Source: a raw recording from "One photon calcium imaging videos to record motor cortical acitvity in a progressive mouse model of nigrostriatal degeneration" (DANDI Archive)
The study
MitoPark mice, which progressively lose nigrostriatal dopamine neurons, and control mice were imaged repeatedly at several ages during a reach-to-grasp task. The study asks how motor cortical activity and skilled movement change as striatal dopamine declines.

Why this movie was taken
It is one recording of many in this longitudinal collection, not chosen for what it shows. MitoPark mouse ncb2696, 18-week age point, freely moving; no reach times are given. Primary motor cortex (M1), listed as layer 5 corticospinal cells, is viewed from the side through a prism GRIN lens with a head-mounted one-photon microscope. Virally delivered CaMKII-GCaMP6f brightens as calcium rises when a neuron fires. Left: fluorescence with out-of-focus glow; blood vessels look dark. Right: same field, local dF/F (-0.7% black to +9.1% white), with a 25 px blur subtracted to remove field-wide changes and each pixel zeroed at its 25th percentile; vessel edges can show with motion or width changes. The clip runs 0-59.45 s, 171 frames about 0.35 s apart, each averaging 7 raw frames taken at 20 Hz, so fast events are smoothed. It is an excerpt of a longer session (raw frames 3097-4293 of 25758). No motion or bleaching correction; scale not recorded; the view may be rotated or mirrored.

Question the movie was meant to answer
Which places in this M1 field change in calcium signal during the clip, when, and how strongly?

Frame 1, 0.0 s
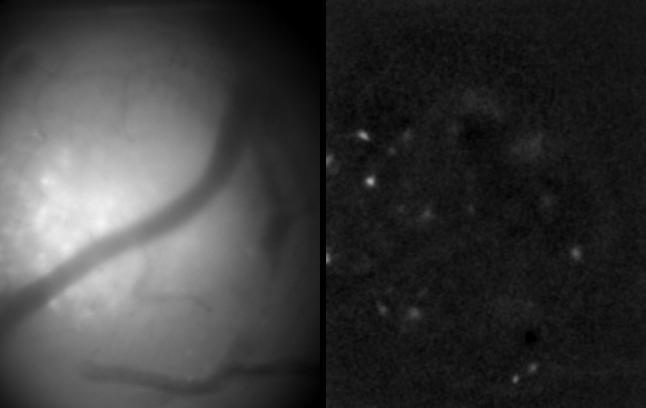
These are excitatory neurons of the mouse primary motor cortex, recorded as layer 5 corticospinal cells, whose axons carry motor commands to the spinal cord. They integrate thalamic, cortical and local inhibitory input. When they fire, calcium enters through voltage-gated channels and GCaMP6f brightens, then fades over some hundreds of milliseconds as calcium is cleared, so a spot reports recent spiking rather than single spikes. In MitoPark mice, dopamine neurons fail progressively. Striatal dopamine loss is thought to alter basal ganglia output to thalamus and, through it, the drive to these cells. The recording probes how much and in what pattern they fire at 18 weeks; one clip without a control or reach times cannot show a disease effect.

At this moment activity is sparse: roughly a dozen compact, probably somatic foci stand above their own baselines while most of the field is quiet. The two strongest lie in the brightly labelled tissue on one side of the large vessel; weaker ones lie across it, including a close pair beside the lower vessel. Broad faint patches are probably out-of-focus cells or neuropil. The vessels are dark because blood absorbs light and lacks indicator. Without an earlier frame, I cannot tell whether these transients are rising or decaying.

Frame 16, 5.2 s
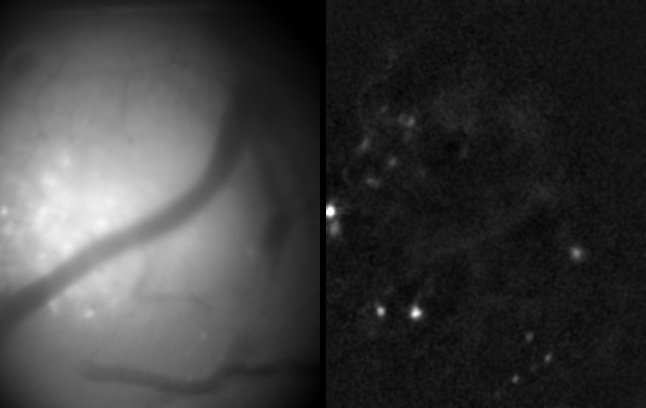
The active set of neurons turns over within seconds, as cells fire in brief, staggered bouts instead of together. Of the two strongest cells at the start, one fades by 1.7 s and the other declines more slowly, suggesting falling spike rates and calcium clearance. A cell cut by the field's edge flashes to about 7% at 1.0 s and halves in just over a second. Across the large vessel, two neighbours peak in turn: one at about 1.7-2.8 s, partly recovering by 5.2 s, the other climbing from 3.5 s to a peak near 4.5 s and staying strong. A thin streak runs out from the second at 4.2-4.5 s and fades as the soma passes its peak, so it is probably its dendrite filling with calcium. Another cell at the field's edge rises from 3.8 s to become the brightest.

One cell above the lower vessel starts below its own baseline and brightens by 2.8 s, so the dark spot was probably a temporarily quiet neuron. Another nearby peaks at 2.8 s, while a cell beyond the large vessel stays moderately raised throughout, suggesting sustained firing. The vessels hold still, which argues against motion. Different inputs or intrinsic excitability could stagger these cells; behaviour is unknown.

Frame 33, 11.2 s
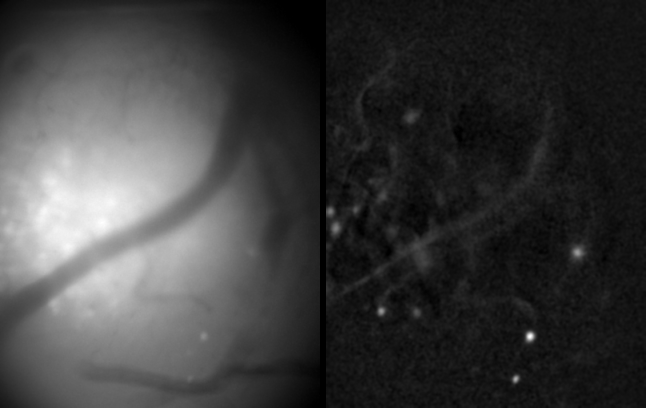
Firing passes to a new set of neurons, while earlier bouts wind down at different rates. Beside the lower vessel, one cell fades to near baseline by 7.7 s, starts again at 8.4 s and nears 9% at 10.1 s, as expected when a burst of spikes drives calcium entry. Its neighbour nearer the vessel rises from 9.4 s and peaks with it at 10.1 s, as the two did more weakly at 2.8 s, so the pair may share input, though two coincidences cannot show this. The edge cell declines from 5.6 s, smoothly and with a time constant near 4 s, so slow calcium clearance may shape its fall. The cell beside it brightens to about 7.3 s. A thin curved line joining these cells to a third bright soma builds from 4.9 s, is clearest at 5.6-7.7 s and is gone by 9.1 s; it is probably a dendrite or axon filling with calcium. Just below the large vessel, one cell decays while the other dips to 7.7 s and then bursts twice, peaking at 8.8 and 10.1 s. The cell beyond the large vessel remains raised.

The large vessel and finer ones light up faintly at 7.3 s, clear, and return more strongly at 11.2 s, when the tissue shifts by a few percent of a soma's width. Slight tissue or focus movement, or changing vessel width, is likelier than firing there.

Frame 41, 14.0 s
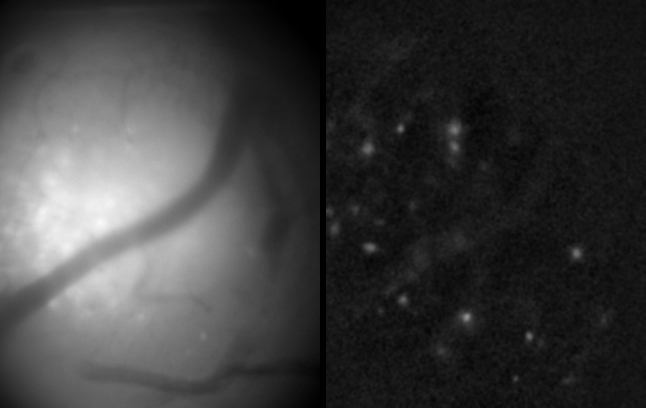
The active set turns over again, this time mostly into the brightly labelled tissue, where at least four neurons fire in succession. One cell is near baseline at 11.5 s, strong by 12.2 s and clearly dimmer by 13.6 s: a rapid calcium rise as spikes open voltage-gated channels, then a slower decline. A second, farther from the large vessel, peaks at 12.6-12.9 s and fades as its immediate neighbour rises through 14.0 s. Two more rise from about 12.9 s. Across the large vessel, one neuron peaks near 13.3 s, and another climbs gradually from 12.2 to 14.0 s, suggesting continued spiking.

The pair by the lower vessel fades together over some two seconds. That supports shared timing but does not establish shared input. Their smooth declines, with time constants of about 2.4-3 s, fit slow calcium clearance as well as tapering firing. The cell beyond the large vessel persists, somewhat weaker. Vessel signals largely clear by 12.2 s while these compact foci rise separately, so neuronal firing explains them better than motion.

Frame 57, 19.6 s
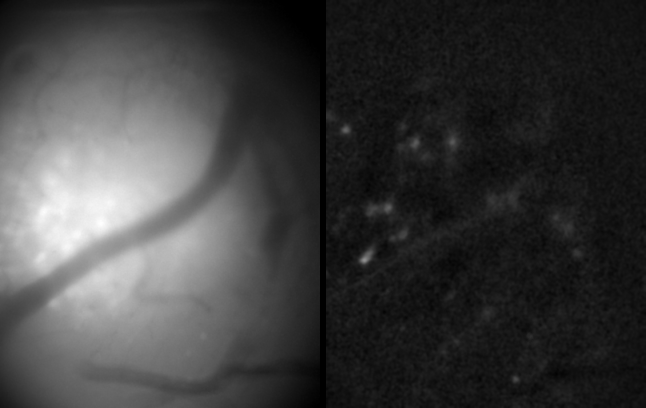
Firing thins out across the M1 field, then a small new group starts up within about a second. In the brightly labelled tissue, two adjacent cells active at 14.0 s dim over about four seconds, through tapering spiking, slow calcium clearance or both. A different pair nearer the field's edge rises by 15.7 s, peaks at 16.1 s, stays up at 16.8 s and fades by 18.5 s. Across the large vessel, one cell near the lower vessel peaks at 15.7 s. The neuron beside that vessel, one of the earlier pair, peaks at 17.8 s, when its partner shows a small bump: their third coincidence. The cell beyond the large vessel dips at 16.8 s and recovers by 17.8 s, suggesting that its earlier sustained firing breaks into bouts.

By 18.5 s few strong foci remain. From 18.9 s several neurons in the bright tissue and one across the vessel rise in staggered order, the strongest, elongated focus peaking at 19.2 s. The large vessel's edge lights up most clearly at 19.6 s, after these foci have started, and the tissue barely shifts, so firing explains them better than movement.

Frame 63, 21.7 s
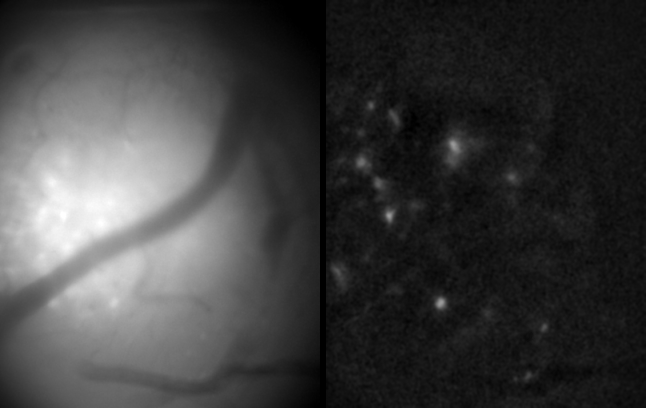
Firing moves to a different set of M1 neurons as the small group of the previous second winds down. The elongated focus beside the large vessel loses more than half its signal between 19.6 and 20.6 s and remains visible at 19.9 s, after the vessel edge has largely cleared, so movement does not explain it. Foci beyond the large vessel also fade by 21.0 s.

From 20.6 s a chain of compact foci appears in the brightly labelled tissue. Two of its cells and one round cell just across the large vessel step up within the same third of a second, which suggests shared drive. Vessel edges light up again only afterwards, at 21.0-21.3 s, so movement may add to the chain's appearance but did not start it, and several foci persist at 21.7 s once most of that signal has gone. The round cell brightens steadily from 20.6 to 21.7 s, as expected if repeated spikes add calcium faster than it is cleared.

Another neuron, beside a fine vessel, brightens sharply at 21.7 s with a surrounding glow, probably scattered light or neuropil. Its earlier streak could be a process or the vessel's edge.

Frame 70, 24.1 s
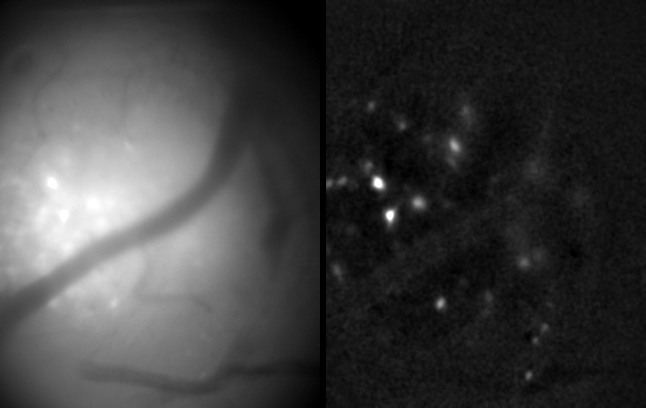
Firing in the brightly labelled tissue concentrates in two neighbouring neurons, which climb over about two seconds to become the strongest in the field, while other members of the chain fade or stay weak. This divergence argues against shared movement as the main cause. Both cells also stand out in the raw fluorescence and stay bright as the vessel-edge signal comes and goes, so sustained spiking probably loads calcium faster than pumps and exchangers remove it. A third neuron beside them rises more gradually from about 22.4 s and is still bright at 24.1 s, perhaps recruited later by overlapping input.

The cell beside the fine vessel and the round one across the large vessel both peak near 22.4 s, then lose 40-50% together by 24.1 s. Firing may taper, or it may stop and leave calcium to clear slowly. The former's halo shrinks while its soma brightens, so scattered light from that cell alone is now unlikely; neuropil or an out-of-focus neighbour fits better.

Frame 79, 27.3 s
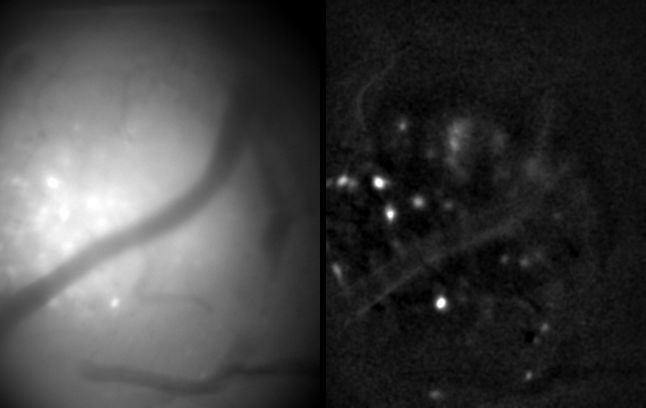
Two modes of firing now coexist: a few neurons hold high calcium for seconds while others fire briefly around them. The two dominant cells in the brightly labelled tissue remain strong throughout, far longer than one GCaMP6f transient, so spikes must keep bringing in calcium. The round cell across the large vessel reverses its decline: it climbs from about 24.5 to 25.9 s and stays bright, implying a second, sustained bout. A group near the field's edge also brightens from 25.2 s.

By contrast, the third neuron beside the dominant pair dips at 25.9 s and recovers by 26.6 s, while a small focus next to it peaks near 25.2 s and fades. This divergence among close neighbours suggests differing input or excitability.

The cell beside the fine vessel loses its sharp soma as the surrounding glow broadens, supporting neuropil or out-of-focus cells as the glow's source. Vessel edges light up at 27.3 s, however, so movement may add to the latest broadening.

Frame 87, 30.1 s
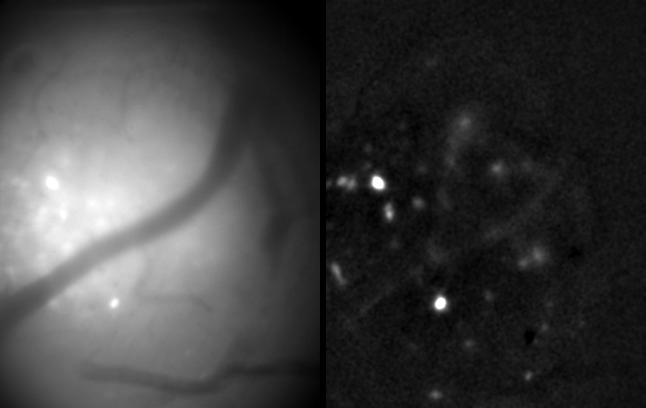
The dominant pair of neurons in the brightly labelled tissue now diverges, showing that sustained firing is set cell by cell even between close neighbours. One holds strong calcium and climbs further by 29.7-30.1 s, so its spiking probably intensifies. The other gradually weakens from 27.3 s, suggesting fewer spikes; its two-part look at 30.1 s may mean that a second cell overlaps it. The round neuron across the large vessel stays very bright, now more than four seconds into its bout.

Around them, shorter bouts continue. Small foci near the brighter cell appear by 28.3 s and fade by 29.7 s, while the third neuron dims by 30.1 s. Beyond the large vessel, two adjacent foci strengthen together from about 28.7 to 29.7 s, perhaps through shared input or overlapping light.

The glow beside the fine vessel remains strong at 28.7 s, when vessel edges are faint, then fades. Neuropil or out-of-focus firing therefore explains it better than movement.

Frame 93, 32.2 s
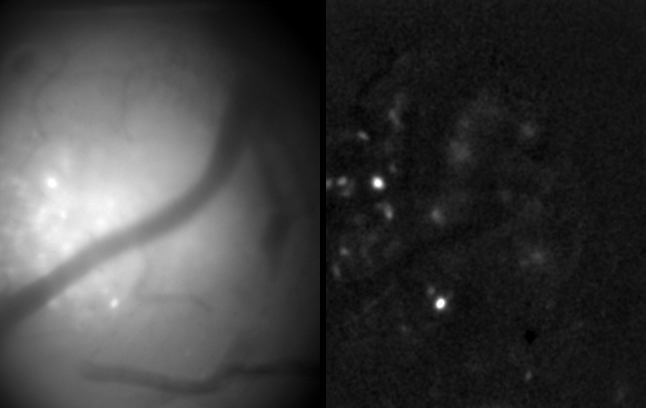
Sustained firing begins to wane in the round cell across the large vessel, whose raw fluorescence loses about a third of its excess between 30.4 and 32.2 s. The leading cell in the brightly labelled tissue sits at the display limit until about 31.8 s, so its changes are hidden and no decline is yet clear. Both remain the strongest signals at 32.2 s. The round cell's gradual fall may mean fewer spikes, slow calcium clearance or both. A short spur beside it appears at 30.8-31.1 s and fades by 31.8 s. It may be a proximal dendrite filling briefly. A separate small focus on the cell's other side emerges from 31.5 s, probably a neighbour.

The two-part signal between the leading cell and the field's edge shows separate lobes by 30.8-31.1 s, then weakens, supporting overlapping cells. Beyond the large vessel, the smaller of the adjacent foci nearly disappears while its partner persists as a faint glow.

New foci at 32.2 s, some in the bright tissue and one near the large vessel, may mark fresh recruitment, but that vessel darkens simultaneously, so movement could contribute.

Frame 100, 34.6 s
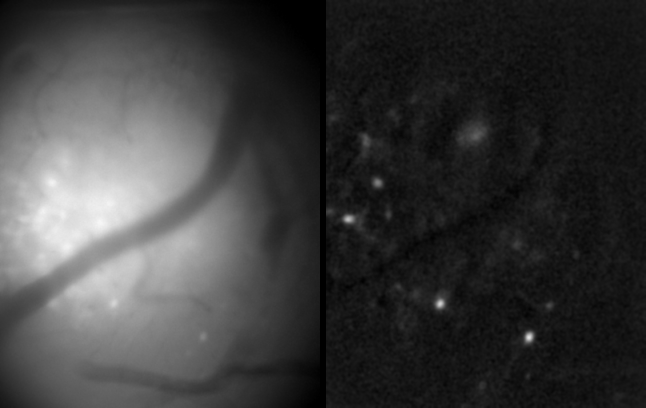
Sustained firing keeps running down in the two long-active neurons while one that had been quiet since about 21 s is recruited again. The leading cell in the brightly labelled tissue dims steadily from 32.5 to 34.6 s and the round cell across the large vessel falls more slowly. Both declines are smooth, with time constants of about 2.4 and 3.5 s. Slow clearance from calcium-loaded cells that have stopped firing would look like this, and so would tapering spikes.

The neuron above the lower vessel sits below its baseline until 32.5 s, nears it by 32.9 s, is bright at 33.6 s and strongest at 34.6 s, when it also stands out in raw fluorescence. Because baseline is its own 25th percentile, the dark phase probably marks low calcium during a pause, and the climb renewed spiking. Its earlier partner beside the lower vessel stays silent, so the two need not fire together.

A cell near the field's edge brightens sharply from 34.3 s. A broad glow above the large vessel builds from 33.6 s, probably out-of-focus cells or neuropil. Elongated foci near a fine vessel appear as that vessel darkens, so movement may contribute, but one stays bright at 33.9 s.

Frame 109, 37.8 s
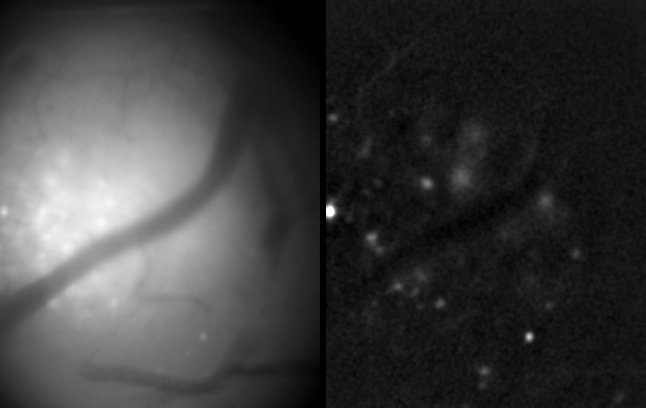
Firing spreads to many briefly active M1 neurons as the long bouts end. The round cell across the large vessel dims to a faint remnant by 37.8 s, and the leading cell fades by about 36 s. The neuron above the lower vessel climbs on to nearly 9% at 35.3-35.7 s, then falls from about 36.4 s, so its bout lasts several seconds after its pause.

The edge cell that was the brightest in the field near 5-6 s, quiet since about 20 s, fires again. After a small transient at 35.0 s it climbs from 36.4 s to become the strongest by 37.8 s, when it also stands out in raw fluorescence, so repeated spikes probably add calcium faster than it is cleared. Two clusters flanking the large vessel are recruited in turn: the one in the bright tissue is up by 35.3 s, the one across it by 36.7 s. Both peak near 37.1 s, perhaps through overlapping input.

The broad glow dips at 35.7 s, recovers, then fades as another appears nearer the large vessel at 37.8 s, suggesting separate out-of-focus sources.

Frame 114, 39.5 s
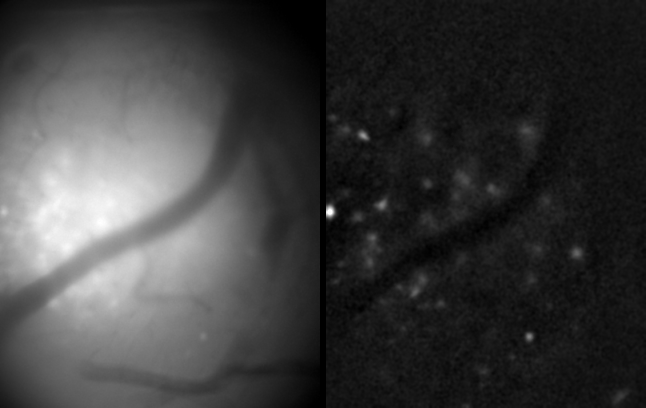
Firing becomes distributed across many neurons in modest, staggered bouts, while the edge cell, still the strongest, passes its peak. Its dF/F is clipped at the display limit, but its raw fluorescence peaks near 38 s and loses about a third by 39.5 s, so its spiking has probably slowed or stopped. In the brightly labelled tissue, one previously active cell fades steadily from 38.1 s as a neighbour emerges at 38.5 s and strengthens to 39.5 s. A small focus beside a fine vessel climbs from 38.8 s and also appears in raw fluorescence, so it is probably a newly active cell, although that vessel sharpens too and focus may contribute. Beyond the large vessel, the recurrent cell starts another bout, while the neuron above the lower vessel keeps dimming.

The glow near the large vessel stays strong at 38.1 s as that vessel's dark signal weakens, making movement an unlikely cause. It then shrinks and reveals a compact focus, consistent with overlapping sources. The vessel darkens again from 38.5 s; dilation, slight movement or background subtraction against brighter tissue could each explain this.

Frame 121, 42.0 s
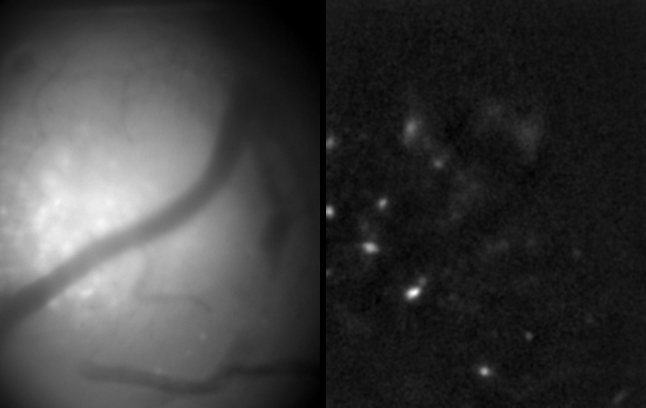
Firing narrows from many modest bouts to a few strong ones. In the brightly labelled tissue, one neuron climbs to a peak at 40.2-40.6 s and fades by 42.0 s. A thin streak appears as its soma brightens and weakens afterwards, so it is probably the proximal apical dendrite filling with calcium; in visual cortex, layer 5 trunk and soma calcium signals are highly correlated (PMC6974354). As that cell declines, a neighbour brightens by 41.3 s and stays up.

Just across the large vessel, another neuron jumps between 40.6 and 41.3 s to become the strongest, as expected from a burst. The small lobe beside it was already visible and barely scales with it, so a separate cell is likelier than a dendrite.

Beside the lower vessel, a cell weakly active since about 37 s peaks near 41.6 s. It is not the partner of the neuron above that vessel: that partner stays silent while the neuron itself keeps dimming. The edge cell and the recurrent cell beyond the large vessel wind down. Diffuse glows persist although the vessel's dark signal has largely cleared, favouring out-of-focus cells or neuropil.

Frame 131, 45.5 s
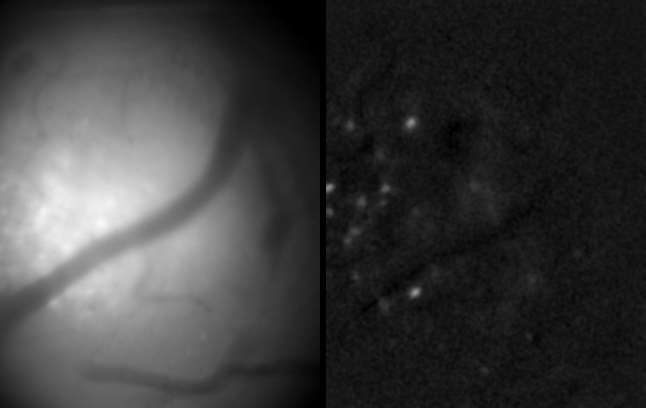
Firing drops to a low level from about 43.4 s, when roughly half as many sources are active as at 42.0 s, and stays low to 45.5 s with a few strong cells carrying it. In the brightly labelled tissue, the neuron that peaked near 40.6 s fires a second bout, surging at 42.7-43.0 s and fading over the next two seconds, while the neighbour that was bright at 42.0 s winds down. A thin streak runs from it along its earlier path to a focus that brightens at the same time; this could be its dendrite or a second, overlapping cell. A cell at the field's edge also rises, to 44.8 s.

Across the large vessel, the strongest cell falls to 43.7 s and is bright again by 44.4 s, so a second burst probably reloads it with calcium. Its small lobe strengthens to 42.7 s as the cell dims and stays faint during the rebound, which further supports a separate neuron. The cell beside the lower vessel fades to a trace.

By 45.5 s a compact cell appears within the area of an earlier diffuse glow, probably a newly firing in-focus soma. Weaker foci emerge as the large vessel's edge darkens, so movement may contribute to those.

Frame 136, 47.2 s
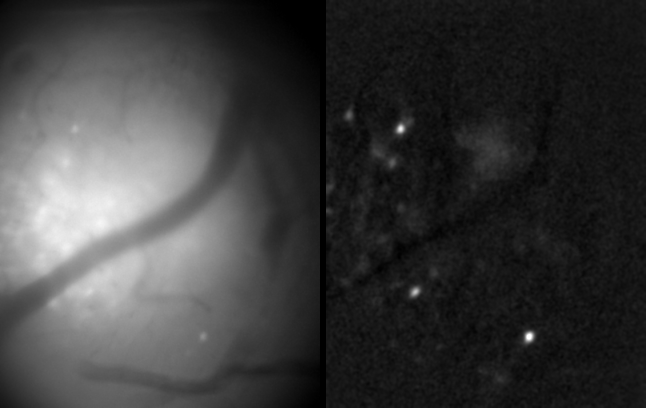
Firing concentrates in a few neurons again as the weak foci of 45.5 s fade. The neuron above the lower vessel starts a second strong bout. It is near baseline at 45.8 s, clear by 46.2 s and the strongest signal at 47.2 s, when it also stands out in raw fluorescence, so repeated spikes probably add calcium faster than it is cleared.

The cell just across the large vessel surges to about 46.5 s, then declines as that neuron keeps rising, so their timing is independent. In the bright tissue, one cell fades as its immediate neighbour brightens. Both foci are visible at 46.5 s, so firing passes between two cells rather than one cell shifting.

A broad glow above the large vessel builds from 46.2 s while that vessel's dark signal is largely cleared, favouring out-of-focus cells or neuropil. Vessel outlines darken again at 47.2 s, so movement or background subtraction may add to its latest spread.

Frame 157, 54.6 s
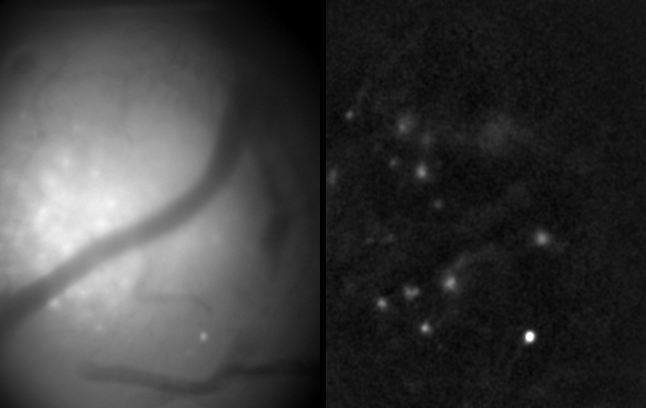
Firing broadens into a cluster of newly active neurons across the large vessel, while one cell fires in a waxing and waning bout. The neuron above the lower vessel dims to about half by 50.4 s, then brightens from 50.8 s and is strongest at 53.2-54.6 s, so its spiking probably slows and intensifies again. Beyond the large vessel, a neuron that had been quiet until now climbs from about 48 s to a peak near 52.1 s and stays raised. It lies closer to that vessel than the recurrent cell, which stays at baseline.

In the bright tissue, one neuron fades as its neighbour peaks at 49.7 s and declines; another is bright by 54.6 s. The cell just across the vessel dims until a partner close on its other side almost matches it. The small lobe seen earlier is silent, so at least three cells lie close together here.

Three more neurons there emerge between 52.1 and 54.6 s. Vessel edges are quiet by then, which favours firing over movement. One has a curved streak that appears at 54.2 s as its soma brightens, possibly a dendrite filling with calcium, though a fine vessel runs close by. The broad glow peaks at 49.7-50.0 s and fades as vessel outlines weaken, consistent with out-of-focus activity.

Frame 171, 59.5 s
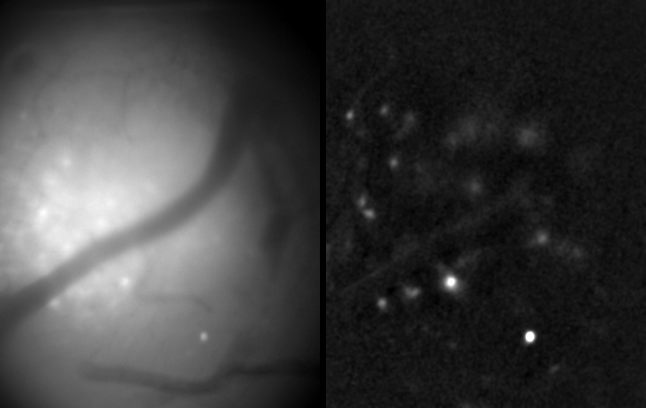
Two neurons across the large vessel fire strongly and for seconds while their neighbours' bouts come and go. The cell with the curved streak climbs from 54.6 to 58.8 s and stands out in raw fluorescence from about 57.0 s, so repeated spikes probably add calcium faster than it is cleared. Its streak stays for the rest of the clip, at roughly constant strength, and did not light up during earlier vessel flickers. A process filling with calcium is therefore likelier than a vessel edge, although its signal does not scale with the soma. The neuron above the lower vessel sits at the top of the dF/F display range, but its raw fluorescence swells in two waves, to about 55.3 and 58.4 s, ending about a third above its level at 54.6 s, as renewed bursts would produce.

Nearby, one cell fades by about 57.0 s, a second peaks near 56.7 s, and the two-lobed pair brightens by 57.7-58.8 s. In the bright tissue, firing passes from an edge group at 56.3 s to two adjacent cells, up in turn by 58.8 s. Vessel edges light up at 59.5 s, so movement may affect the final faint signals. The clip ends with staggered firing still under way.

